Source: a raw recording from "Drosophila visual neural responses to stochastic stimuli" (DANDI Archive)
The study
The authors changed ion channel expression in single cell types of the fly's motion-detection circuit and asked how the timing of excitatory and inhibitory inputs affects the speed tuning of motion detection. Direction-selective T4 cells (light edges) receive excitation from Mi1 and Tm3 and inhibition from Mi4 and CT1.

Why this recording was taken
It is one of many, here from a female control fly with no manipulation listed; other recordings in the set come from flies with a potassium channel overexpressed, or a nicotinic acetylcholine receptor knocked down, in Mi1. Mi1 neurons in the optic lobe of a living fly express GCaMP6f (brighter when calcium rises), imaged by two-photon microscopy at 930 nm. One greyscale fluorescence panel; no label names the structures in view. The session used visual stimuli, but what was shown during this clip, and when, is not stored. Each movie frame averages 4 raw frames (about 0.31 s), so faster changes are blurred; the clip is an excerpt of about 60 s from a longer recording. Times assume 13 Hz (the series header says 3 Hz, taken to be an error). Light smoothing, fixed contrast, scale not recorded. Frames appear already motion-corrected, which can leave black margins or jumps; stripes or uniform flicker are probably stray stimulus light. The clip was not chosen for its content and may be uneventful.

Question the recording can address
Does Mi1 fluorescence change over this minute in a control fly, and if so where and when?

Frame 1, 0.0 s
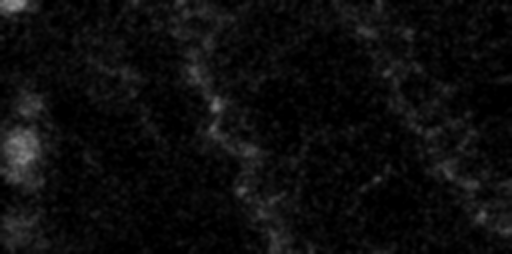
Mi1 neurons carry light-increment signals through the fly's medulla, with about one cell per visual column. From other work, photoreceptors drive L1, which hyperpolarises when light increases. L1 then releases less inhibitory glutamate, so Mi1 depolarises, calcium enters, and its terminals in layer M10 release acetylcholine onto T4 dendrites. T4 combines this excitation with Tm3 input and with inhibition from Mi4 and CT1, so the duration of the Mi1 response helps set the speed T4 prefers. This control recording shows Mi1 with its native channels and receptors, the reference for flies whose Mi1 responses are altered.

GCaMP6f marks two roughly parallel, beaded bands and a patchier, brighter group at one edge of the field. The bands probably cut across arbors of neighbouring Mi1 columns in separate medulla layers, the beads being local branches or varicosities, and the faint strand between them may be a connecting neurite. The brightest, rounded patch could be a cell body or a dense arbor; one frame cannot settle it.

Most Mi1 processes are dim, consistent with low calcium. But brightness also depends on indicator level and how much of the cell lies in the plane, so the bright patch is not yet evidence of activity; only change over time can show that.

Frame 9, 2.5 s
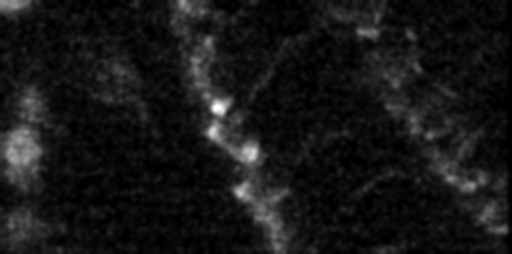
Calcium appears to rise quickly across many Mi1 arbors. After about two seconds of only small fluctuations, GCaMP6f in the middle band brightens between 2.2 and 2.5 s, most strongly in its beads, which gain two- to threefold, while the parallel band gains roughly 40%. Since the beads sit at different points along the band, probably in several columns, Mi1 cells seem to be responding together. A light increment releasing them from L1 inhibition would do this, though no stimulus record confirms it.

Beads may outshine the neurites because voltage-gated calcium channels are concentrated there, or simply because they hold more indicator. The main edge patch brightens too, by about 40%, as does the smaller patch above it, so these structures share the event but gain proportionally less than the beads. A weaker signal would suit cell bodies, which in flies hang on thin neurites away from the synapses, but weakly responding arbors are also possible. The background stays dark, which argues against stray light. Fine strands between the bands also become clearer, so a small focus shift may contribute; the decay should help tell.

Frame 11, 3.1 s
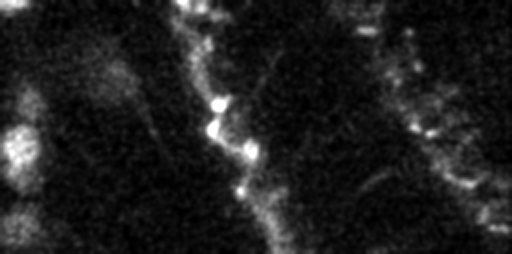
Calcium in the Mi1 arbors probably keeps climbing: the middle band's beads brighten further by 2.8 s, and the three largest stay bright at 3.1 s, some at the display ceiling, so a peak could be hidden. GCaMP6f usually rises faster than this, so a purely optical lag is unlikely; continued calcium entry while Mi1 stays depolarised would fit.

The main edge patch climbs step by step over the same frames and by 3.1 s stands at about 2.4 times its level at 2.2 s. It therefore started with the beads and is filling more gradually, as a cell body might when calcium spreads into it from the neurite, although it could also be a separate cell with its own drive.

The parallel band also gains, to roughly twice its starting brightness, and its puncta and branches at 3.1 s match those at 2.5 s. The field slides slightly sideways at 2.8 s, but the optical section is nearly the same before and after, so refocusing explains little of the gain and both bands probably report calcium. A dim, rounded body between the edge patches and the middle band brightens as well and shows a thin neurite leaving it, so it looks like an out-of-focus Mi1 soma with its primary neurite. No decay is visible yet.

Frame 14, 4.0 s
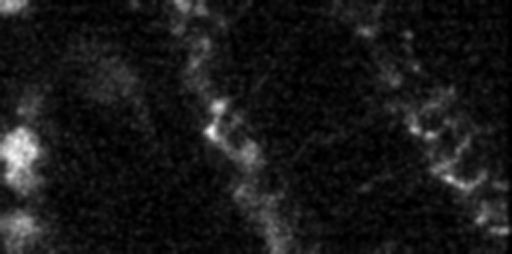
Calcium is probably now falling in the middle band's Mi1 arbors, as expected if L1 inhibition returns, the cells repolarise, and pumps clear calcium. The band dims from 3.4 s on; its two upper beads stay near the display ceiling at 3.4 s, then weaken in place by 4.0 s. A decline over several hundred milliseconds fits calcium clearance plus GCaMP6f's own decay, and makes a transient response more plausible.

The third large bead and the one below it fade slightly earlier than the upper two. A column with different timing could do this, as could a small tilt, and the step is close to the frame interval. The parallel band dims as well, but at 4.0 s it still shows the same branches as at 3.1 s, so the plane has hardly moved and loss of focus explains little of the fall.

The edge patches do not follow the beads down. The main one holds its peak until 3.7 s and has lost only about 15% by 4.0 s, while the patch below it is still brightening. Calcium therefore peaks later and lingers in these rounded structures. Slow filling and clearing of cell bodies would fit, but so would separate cells with later drive, and their identity remains open.

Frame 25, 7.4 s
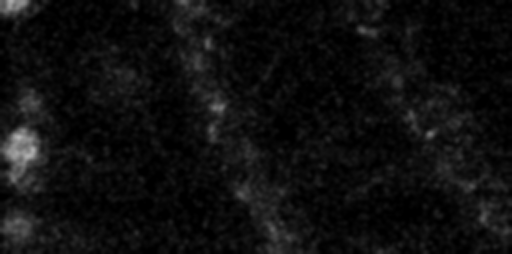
Calcium keeps falling in the middle band's Mi1 arbors while the main edge patch has a separate, later transient. The beads are much dimmer by 5.2 s and have not regained their earlier brightness by 7.4 s, consistent with calcium being cleared and no comparable new drive arriving. The lower edge patch reaches its peak only around 4.3 s, more than a second after the beads, and then declines.

The main patch, which had dipped by 4.9 s, climbs again to the display ceiling at 5.5 s, then falls until about 6.8 s, ending dimmer than at 4.0 s. The adjoining lobe gains only a little and the beads stay near rest. The plane slips briefly at 4.9 s, when the parallel band blurs, but by 5.5 s that band again shows its earlier branches and the main patch is brighter than it was at 4.3 s in nearly the same plane. This favours a real calcium rise in that one cell, perhaps because its column receives a light increment of its own, though a small shift through a rounded body could enlarge the jump.

The patches are smooth, rounded and spaced in a row outside the arbor bands, where the medulla cortex holds the cell bodies of medulla neurons (PMC5991427). They are therefore more likely Mi1 somata than columnar arbors.

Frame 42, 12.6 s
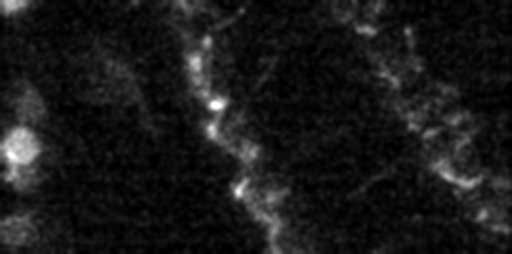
Calcium rises again across the middle band's Mi1 arbors, after several seconds with only small fluctuations. Between 11.7 and 12.6 s, most of it in the last step, the beads brighten together with the processes joining them, and one reaches the display ceiling. Two of the strongest sites also led the first rise, so the same varicosities may be responding again to shared visual drive. The stimulus is unknown, and two events do not establish a rhythm.

The parallel band gains too and looks crisper at 12.6 s than at 12.0 s, when the field briefly slipped. But at 9.2 and 11.7 s that band already showed much the same branches while the middle band stayed about half as bright or less, so refocusing is unlikely to explain the gain. The dark background argues against stray light.

The main edge patch brightens by about 70%, not far short of the beads' doubling, and now forms a smooth, round disc, as expected of a cell body. If it is an Mi1 soma, calcium reaches it during the same response as the arbors, within the time between frames.

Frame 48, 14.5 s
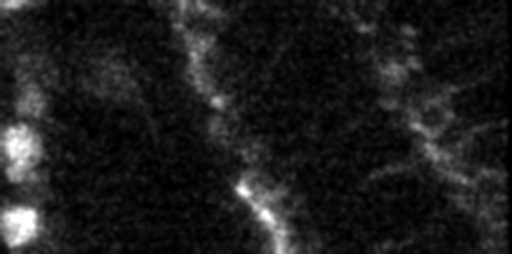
Calcium is falling again in most of the middle band's Mi1 arbors. The beads hold much of their brightness to about 13.2 s, then fade by 14.2 s, while the parallel band keeps many of the same sharp branches. That makes clearance after a second transient likelier than loss of focus.

The probable somata follow a later course. The main edge disc peaks around 13.2 s and dims gradually after 13.8 s, and the lobe beside it peaks at 13.8 s. The lower patch climbs steadily, more than doubling between 12.6 and 14.2 s while the beads are already falling. It was also the late one after the first rise, peaking about a second after the beads. Large volumes that fill and clear slowly would fit, but cells serving other columns, with later drive, would look the same.

At 14.5 s the lower patch jumps to the ceiling, and the middle band's lower stretch brightens as a continuous process while its upper part stays dim. However, the parallel band's branches change and new thin neurites appear in the same frame, so a shift of plane explains most of this last jump, though not the steady climb before it.

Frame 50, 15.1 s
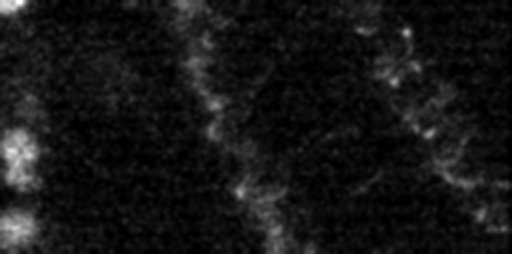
The brief brightening of the Mi1 processes at 14.5 s has already reversed, and a shift of plane explains this better than a third calcium transient. The lower edge patch falls from the display ceiling to moderate brightness by 15.1 s, most of the middle band's loss coming by 14.8 s. That pace alone could fit calcium clearance and GCaMP6f decay. But the continuous lower process also gives way to a bead with a side branch, the dim rounded body nearly vanishes, and by 15.1 s the parallel band again shows the puncta and curved twigs it had at 13.8 s. Clearance would dim the same structures rather than replace them.

The middle band's upper beads stay weak, so there is no sign of renewed shared drive. The main edge disc dims while its lower lobe evens out with it, giving a two-lobed outline. Two adjoining somata, each with its own calcium level, would look like this. The late peak at the edge may then belong to different cells rather than to one slowly filling soma, so the lag behind the beads is weak evidence for slow somatic calcium.

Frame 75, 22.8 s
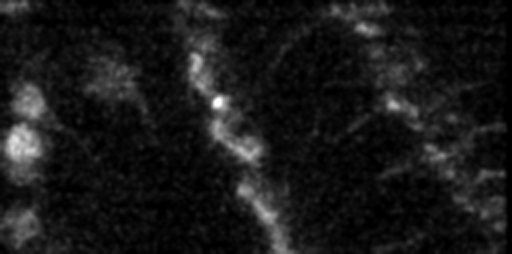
Calcium in the Mi1 arbors stays low for several seconds and then rises again. Both bands and the edge patches fade until about 17.5 s while keeping roughly the same shapes, as expected of falling calcium. The middle band's upper beads recover by 18.5 s and creep up a little further to 20.9 s, with a small gain in the parallel band, before slipping back by 21.5 s. This is close to the size of the random fluctuations, so it may be weak drive or nothing.

Between 22.2 and 22.8 s the middle band brightens strongly into nearly continuous processes, with one bead at the display ceiling. The rise has begun by 22.5 s, while the parallel band still shows its usual branches. At 22.8 s those branches are replaced, the dim rounded body returns with its neurite, and the patch at the field's corner fades, so the plane has clearly shifted in this one frame. The edge patches now form separate discs, one apparently trailing a thin neurite, which strengthens the soma reading.

The main rises near 2.5, 12.6 and 22.8 s are about ten seconds apart, which hints at periodic visual drive. The first two peaked in a nearly unchanged plane, so movement is a poor explanation for the spacing.

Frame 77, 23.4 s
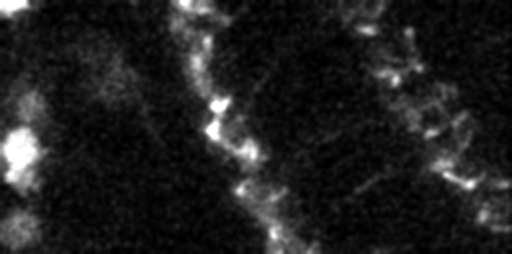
Calcium is probably still rising in the middle band's Mi1 arbors, on top of another change of plane. Three neighbouring beads, only one of them at the display ceiling at 22.8 s, are all at or near it by 23.1 s and stay bright at 23.4 s. They keep their positions while gaining light, which fits calcium entry at the same varicosities better than new structures entering the plane.

Movement is still clear: the parallel band resolves into different puncta and twigs, the dim rounded body and its neurite fade, and the corner patch returns to the display ceiling.

The main edge disc brightens in both steps and saturates by 23.4 s, merging with its lower lobe, while the disc above it dims. If these are Mi1 somata, they may carry different calcium signals, but a tilt or shift of the plane could produce the same split. The main disc again climbs after the beads have nearly saturated, modest support for the delayed somatic signal I had discounted.

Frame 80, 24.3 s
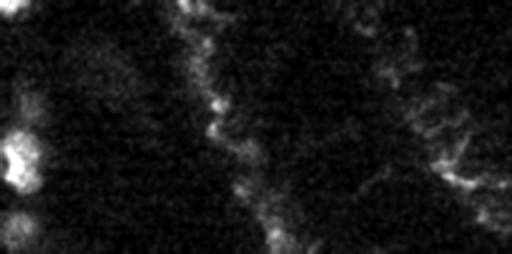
Calcium is probably being cleared from the middle band's Mi1 arbors, in the clearest decay so far. The beads dim step by step from 23.4 to 24.3 s while keeping nearly the same positions and links, so fading of the same varicosities explains this better than replacement by a new plane. The pace of nearly a second fits pumps removing calcium plus GCaMP6f's own decay, as Mi1 repolarises, probably under returning L1 inhibition.

The third bead drops most by 23.7 s, while the upper two fade more gradually. It also faded first after the first rise, so its early loss then may reflect different timing in that column, not only focus. Saturation could also hide early decline in the upper beads.

The parallel band dims too, but its lower branch stays bright, and thin strands weaken, so some focus drift remains. The main edge patch stays bright as its peak moves into the lower lobe: a slow somatic signal, separate adjoining cells or a tilted plane could each explain this.

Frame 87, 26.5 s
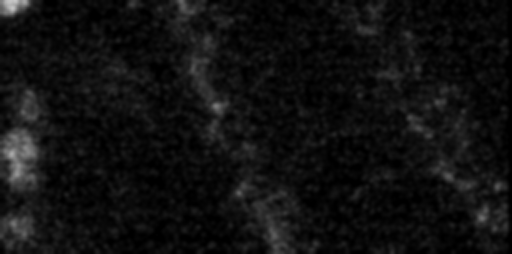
Calcium is returning toward baseline throughout the imaged Mi1 cells, with the edge somata trailing the beads. The main disc's upper part began to dim soon after the beads, by 23.7 to 24.0 s, but more slowly: it loses half its gain by about 24.7 s, roughly 0.7 s after the upper beads did. Its lower lobe peaked only at 24.3 s and halves near 25.0 s. Both reach a moderate level by 26.5 s. The same later course followed the second rise, which supports calcium that lingers in the somata, although display saturation of the disc makes the exact delay uncertain.

As saturation lifts, the patch resolves into two adjoining rounded profiles, clearest at 25.8 s, and the small disc above shows a faint rim around a darker centre. GCaMP6f is largely excluded from nuclei, so these are probably neighbouring Mi1 somata. Their different peak times then mean that two cells, not one, shaped the earlier shift of brightness into the lower lobe.

The middle band fades with one upper bead still visible in place, which fits continued clearance. The parallel band's bright lower branch blurs away by 25.2 s, when the plane briefly slips, and returns only faintly, so focus exaggerates the dimming in that frame.

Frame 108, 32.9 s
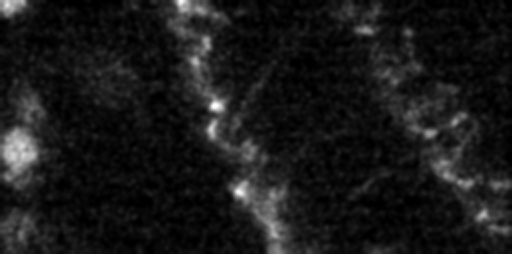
Calcium probably rises again across the imaged Mi1 arbors after about six quiet seconds. Between 32.0 and 32.9 s, the middle band goes from its dimmest to strongly lit, with two familiar beads near the display ceiling and their linking processes filled in. The parallel band brightens at many of the same puncta and branches seen faintly before, so the response may span both layers of the same columns.

This fourth rise comes about ten seconds after the third, as the earlier ones were spaced, so periodic drive now looks likelier than the guess I called it. A repeating light increment relieving L1 inhibition would fit, but regular tissue movement is not excluded. Focus matters: at 29.5 s beads and thin strands sharpened, then faded by 30.8 s, yet gained far less light.

The main edge disc, probably a soma, also brightens by 32.9 s, while the patch below stays dim. The disc's rise overlaps the arbor's here, so its supposed delay gains no support.

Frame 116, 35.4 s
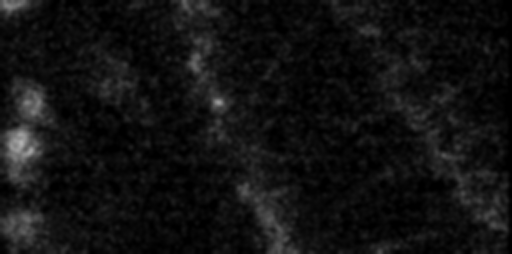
Calcium is probably being cleared from Mi1 arbors in both bands after the fourth rise, with the main edge disc lagging. From 33.2 to 34.5 s the middle band's beads weaken largely in place, and the strongest upper bead outlasts its neighbours. The parallel band dims too but keeps many of its branches, and thin neurites stay visible between the bands. Loss of focus therefore explains little of this early fade, whereas repolarisation and calcium extrusion, slowed by GCaMP6f's own decay, would explain it well.

The main disc, probably a soma, brightens until about 33.8 s, when most beads are already falling, then declines steadily. This corrects my last note: the delay does gain support here. Slow spread into a large cell body with little calcium entry of its own would fit, though this soma cannot be matched to any particular arbor.

By 35.4 s the parallel band blurs while the small disc above sharpens, so a plane shift exaggerates the final loss.

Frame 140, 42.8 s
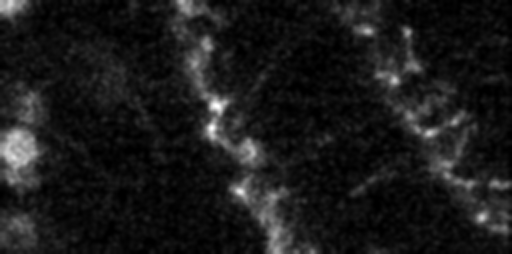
Calcium rises twice in the Mi1 arbors after several quiet seconds. The middle band fades to its dimmest by 37.8 s, builds from 38.8 s to a clear rise at 40.3 s, falls back by 41.8 s and rises higher at 42.8 s, with the upper two beads near the display ceiling. Both gains occur at the same varicosities, and the parallel band keeps its branches at both peaks and during the fall between them. Calcium entry and clearance therefore explain the changes better than focus. The plane slips only briefly, at 39.7 s, interrupting the first rise.

The second rise again falls about ten seconds after the last, strengthening the case for periodic drive. The 40.3 s rise does not fit a single response per cycle; a second light increment within a longer repeating stimulus is possible. The lower bead is brightest at 40.3 s but not at 42.8 s, perhaps because columns are driven differently.

The main disc, probably a soma, brightens both times. In the first it keeps a plateau until 41.2 s, when the lower bead has already lost much of its gain, which again fits calcium lingering in the soma. At 42.8 s it is still rising and no lag can be judged.

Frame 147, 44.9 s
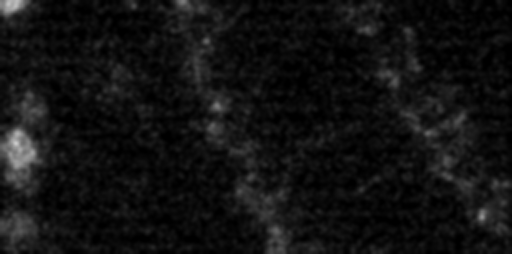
Calcium is being cleared from the Mi1 arbors after this latest rise. The middle band's upper beads stay bright to 43.4 s while its lower stretch peaks, then the whole band falls, most steeply between 43.4 and 44.0 s. By 44.3 s the parallel band again shows much the same puncta and curved branches as at 42.8 s, so the plane is matched, yet the beads are far dimmer. Lower calcium, with Mi1 repolarising, explains that better than lost focus.

The main edge disc saturates by 43.4 s and the small disc above brightens to about 43.7 s, again later than the upper beads. The parallel band blurs and its branches change at 43.7 s, and both discs return near their 42.8 s levels once those branches reappear, so the small disc's late peak in particular is partly a change of plane. The main disc had already peaked a frame earlier, before the plane slipped, but it then loses half its gain only 0.2 to 0.5 s after the beads. The somatic delay is therefore real at most by a frame or two here, and this cycle supports it only weakly.

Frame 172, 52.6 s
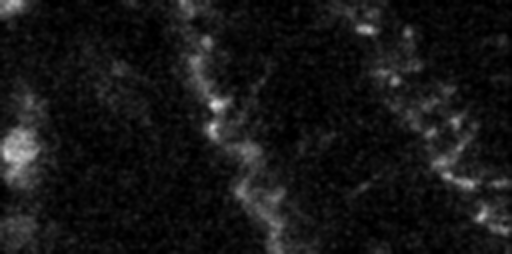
Calcium rises twice again in the Mi1 arbors, repeating the previous paired response about ten seconds later. The middle band fades to its dimmest near 48.9 s, its upper beads and links brighten to about twice their resting level by 49.8 s, fall back by 51.7 s, then rise higher by 52.6 s, when the lower processes fill in too. Similar spacing in both pairs makes a longer repeating stimulus with two light increments likelier; on that reading, the beads' slight gain at 29.5 s, which I put down to focus, may have been a weak first response.

The same varicosities brighten each time, consistent with calcium entry at fixed sites. The parallel band looks fainter and softer in the quiet seconds, but taken together its frames from about 45 to 49 s show the same branches as the bright frames. Its dimming is then mostly low calcium rather than a different plane, and tissue movement is unlikely to set the rhythm.

The main disc, probably a soma, gains only about a quarter at 49.8 s, while the beads nearly double, but it clearly brightens by 52.6 s, perhaps because it follows only the stronger arbor response. No delay can be resolved yet.

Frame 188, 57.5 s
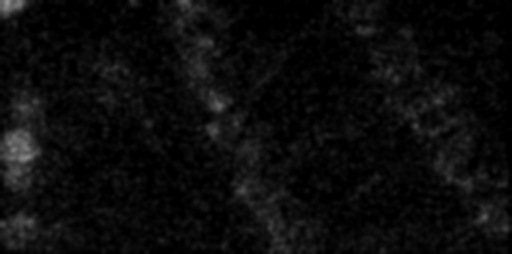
Calcium in the Mi1 arbors probably peaks and is then cleared, with columns peaking at different times. The middle band's two main beads are bright at 53.5 s and much weaker by 54.2 s, when the band's upper end has become brightest, with a cluster of saturated beads. Many parallel-band branches persist to 55.1 s, so focus loss explains little of this early fall. Columns viewing different parts of visual space could respond in sequence, although local tilt could also expose the upper cluster.

The main edge disc saturates at 53.5 s with a thin process leaving its side, which strengthens its identification as a soma with its primary neurite. It stays brighter at 54.2 s than at 52.6 s, while the main beads are already dimmer, then fades gradually. Its outline holds and the adjoining lobe changes much less, so slower somatic calcium regains support after my doubts at 44.9 s.

From 56.0 s signals stay low; blur in the parallel band exaggerates the dimming.

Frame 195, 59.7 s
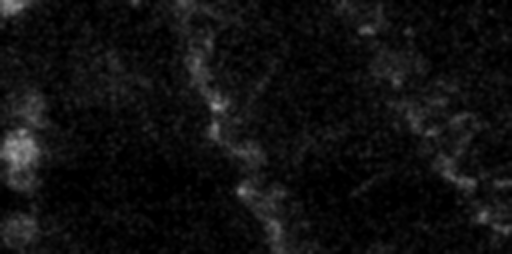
Calcium makes one more small, brief rise in the middle band's Mi1 arbors. The familiar varicosities and their links brighten from about 58.2 s to 59.1 s, roughly doubling, then dim by 59.7 s, with the upper bead outlasting its neighbours by a frame, as it did after the fourth rise.

The plane slips briefly at 58.2 s and the parallel band sharpens again afterwards, so refocusing may supply part of the gain. By 59.7 s, however, its curved lower branches remain crisp while the beads have weakened, which favours calcium extrusion as Mi1 repolarises. The strands between the bands also fade then, from falling calcium or a slight tilt.

This response comes a little over nine seconds after the small rise at 49.8 s, which came about as long after the one at 40.3 s. The main disc, probably a soma, gains about a third or slightly more, much less than the beads in proportion, as it did at 49.8 s. The rise therefore fits the first, smaller member of the paired response, strengthening the case for a repeating stimulus. The clip shows no second rise, and no stimulus record is available to test this.

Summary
Mi1 neurons turn light increments into calcium signals and, from other work, excite T4 dendrites with acetylcholine. Their cell bodies lie in the medulla cortex, with dendrites in layers M1 and M5 and axons in M9 and M10 (PMC5991427). Here GCaMP6f marks a row of edge discs, probably somata, then a beaded middle band, probably M1, and a parallel band, probably M5, beyond which thin axons continue. The output terminals onto T4 may be out of view. Calcium in the middle band rose two- to fivefold six times, with half-rises near 2.4, 12.5, 22.7, 32.5, 42.5 and 52.6 s, 10.0 s apart on average and within about 0.2 s of that interval. Each rise peaked within about a second and mostly cleared over the next one to two. Smaller rises, about twofold in the upper beads, peaked at 40.3, 49.8 and 59.1 s. The same varicosities brightened each time, consistent with calcium entry at fixed sites. The main edge disc usually faded later than the beads, and its second peak at 5.5 s had no matching bead response. A repeating light increment that relieves L1 inhibition would explain the rhythm, but no stimulus record confirms it.

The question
Yes, Mi1 fluorescence changes strongly and repeatedly in this control fly. The middle band changes most; the parallel band roughly doubles at the same times, and the edge discs rise two- to threefold. Focus does not explain this: averaged over quiet seconds, the parallel band shows the same branches as at the peaks, while both bands are less than half as bright. Clear plane shifts are brief, mostly one or two frames, as at 4.9, 14.5, 22.8, 35.4, 39.7 and 43.7 s, and distort those frames only; most of the 14.5 s jump was such a shift. Resting brightness did not decline, so bleaching is negligible. Another fly in this dataset, with a potassium channel overexpressed in Mi1, also cycles about every ten seconds, which suggests a shared stimulus, although two other controls do not in their clips. Display saturation hides some peaks, and stimulus locking cannot be tested directly.

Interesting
1. Mi1 arbors may respond in unequal pairs: smaller rises near 40.3 and 49.8 s preceded larger ones by two to three seconds. Earlier cycles showed at most faint counterparts. Two light increments of different strength, or adaptation, could cause this. Confidence is high for the ten-second rhythm, moderate for the pairs and low for their cause. Aligning raw traces to stimulus times would test it.

2. Probable Mi1 somata lag the arbors. The main disc lost half its gain up to a second after the beads, most clearly after the second, third and sixth rises, and by only a frame or so after the fifth. Large volume and weak electrical coupling to the arbor could slow somatic calcium. Confidence is moderate, because the disc saturates in most cycles and cannot be matched to an arbor. Sparse labelling would let a soma and its own arbor be imaged together.

3. Neighbouring Mi1 cells may differ in timing. The lower edge patch peaked about a second after the beads in the first four cycles, the main disc's lower lobe peaked late at 24.3 s, and the upper cluster of the band peaked at 53.8 s, after the main beads. Different receptive fields crossed in sequence, or cell-to-cell differences in clearance, could explain this. Confidence is low to moderate. Volumetric imaging with receptive-field mapping would separate them.

